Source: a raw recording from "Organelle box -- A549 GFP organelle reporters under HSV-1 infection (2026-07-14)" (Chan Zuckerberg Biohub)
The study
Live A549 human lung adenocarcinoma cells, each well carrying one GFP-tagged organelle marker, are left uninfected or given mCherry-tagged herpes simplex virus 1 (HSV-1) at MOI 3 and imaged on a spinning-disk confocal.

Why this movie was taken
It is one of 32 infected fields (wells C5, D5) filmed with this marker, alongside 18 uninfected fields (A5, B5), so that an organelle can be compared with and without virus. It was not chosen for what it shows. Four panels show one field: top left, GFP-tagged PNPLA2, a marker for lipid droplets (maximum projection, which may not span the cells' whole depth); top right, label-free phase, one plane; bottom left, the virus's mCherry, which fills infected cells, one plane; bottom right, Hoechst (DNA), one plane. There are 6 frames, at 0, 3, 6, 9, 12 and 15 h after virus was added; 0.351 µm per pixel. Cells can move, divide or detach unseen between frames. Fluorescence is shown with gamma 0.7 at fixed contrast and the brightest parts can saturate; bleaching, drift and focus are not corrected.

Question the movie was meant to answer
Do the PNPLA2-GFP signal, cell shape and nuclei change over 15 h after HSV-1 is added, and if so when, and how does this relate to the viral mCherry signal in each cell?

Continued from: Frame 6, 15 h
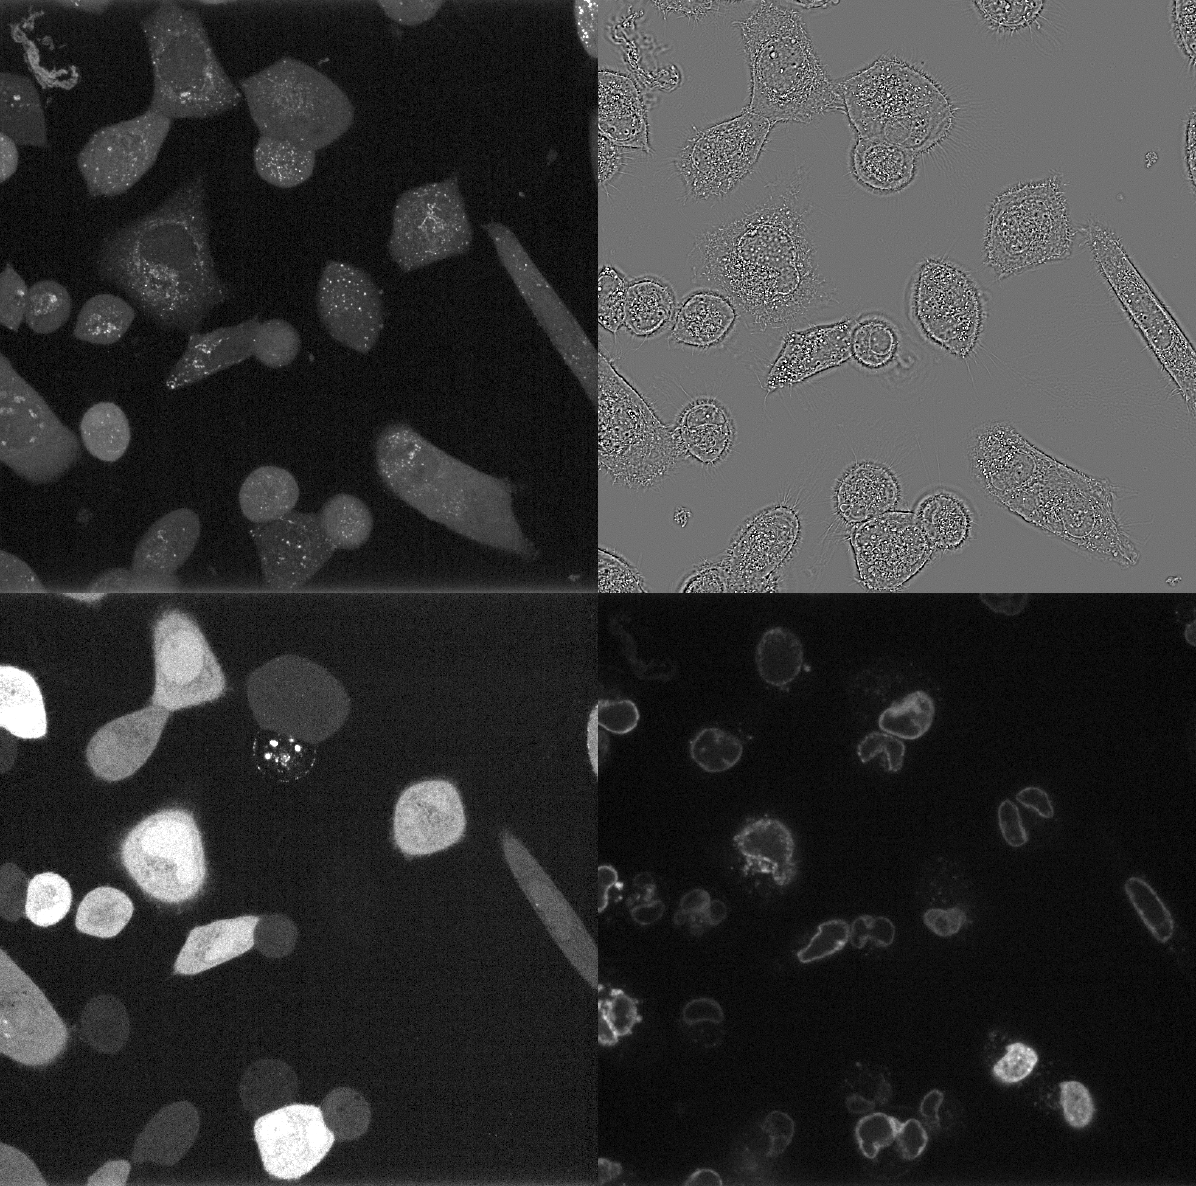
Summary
HSV-1 replicates in the nucleus while its mCherry reports viral expression in these A549 cells. At 0 h most cells are spread, with PNPLA2 (ATGL, a triglyceride lipase) in many puncta over a diffuse pool. By 3 h several cells have retracted, still without mCherry. At 6 h four cells are clearly but faintly positive and at least four more barely so, at 9 h about a dozen, and by 15 h nearly all except two broad lower-right cells and one at the top edge. Expression therefore spreads unevenly, probably because viral dose and progress differ between cells.

From 9 h most positive nuclei carry DNA in a rim around a Hoechst-poor interior. This fits chromatin displaced by viral replication compartments, as known from other work [PMC6832731], though no replication marker is present. PNPLA2 puncta become sparser or dimmer in many spread cells, and threads appear transiently in some cells at 9-15 h. Most infected cells are still attached at 15 h, so late lysis, if it comes, lies beyond the movie.

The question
Largely answered for shape and nuclei, partly for PNPLA2. Shape changes first: from 3 h cells retract, and by 15 h they cover about half their starting area. In two other infected fields the covered area also halves, while in three uninfected fields it grows by roughly a third. Retraction is thus tied to infection or the inoculum and can precede mCherry by hours, although some infected cells re-spread and roundness does not track reporter level cell by cell. Nuclei give the clearest link to mCherry: rims accompany it in most cells at 9-15 h, two slower cells changed from mostly filled to rimmed as faint mCherry appeared between 9 and 12 h, and uninfected nuclei stay filled. Weaker rims without mCherry at 3 h keep the link from being exclusive. PNPLA2 dimming is not specific, since puncta dim at least as much without virus. Long threads were absent from the three uninfected fields and recurred in a second infected well, without a fixed delay from mCherry.

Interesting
1. PNPLA2 forms long threads near reporter onset in the large round cell (9 h, gone by 12 h) and its faintly positive counterpart (12 h), but later in two strong cells. The enzyme may move onto ER, or droplets may align. The threads are clear, and their absence from uninfected fields makes a viral link likely, but only a few fields were compared and a third infected field lacked obvious ones. Co-image ER and neutral-lipid dyes at short intervals, with and without virus.

2. The two cells still mCherry-negative at lower right had among the brightest Hoechst nuclei from the start, and a third such cell stayed negative at least to 12 h. Another, in the bright, diffuse cell, was faintly positive by 6 h, so high Hoechst does not prevent infection. DNA content, dye uptake or cell state might still bias timing, or these cells may have received no virus. Confidence is low. Score starting Hoechst against reporter onset across all fields, and stain viral ICP4.

3. In the upper and central-left infected cells, mCherry is brighter in the nucleus than in the cytoplasm by 15 h; in the upper cell the ratio grows from about 1.1 at 9 h to 1.3. The dark patch in the central-left cell at 9 h is organelle-rich cytoplasm in the nucleus's hollow, not the nucleus. Expanding replication compartments may open nuclear space to the reporter, or organelles may exclude it from the cytoplasm. Confidence is moderate, given one plane and some saturation. Test with z-stacks, a replication marker and a viral DNA polymerase inhibitor.

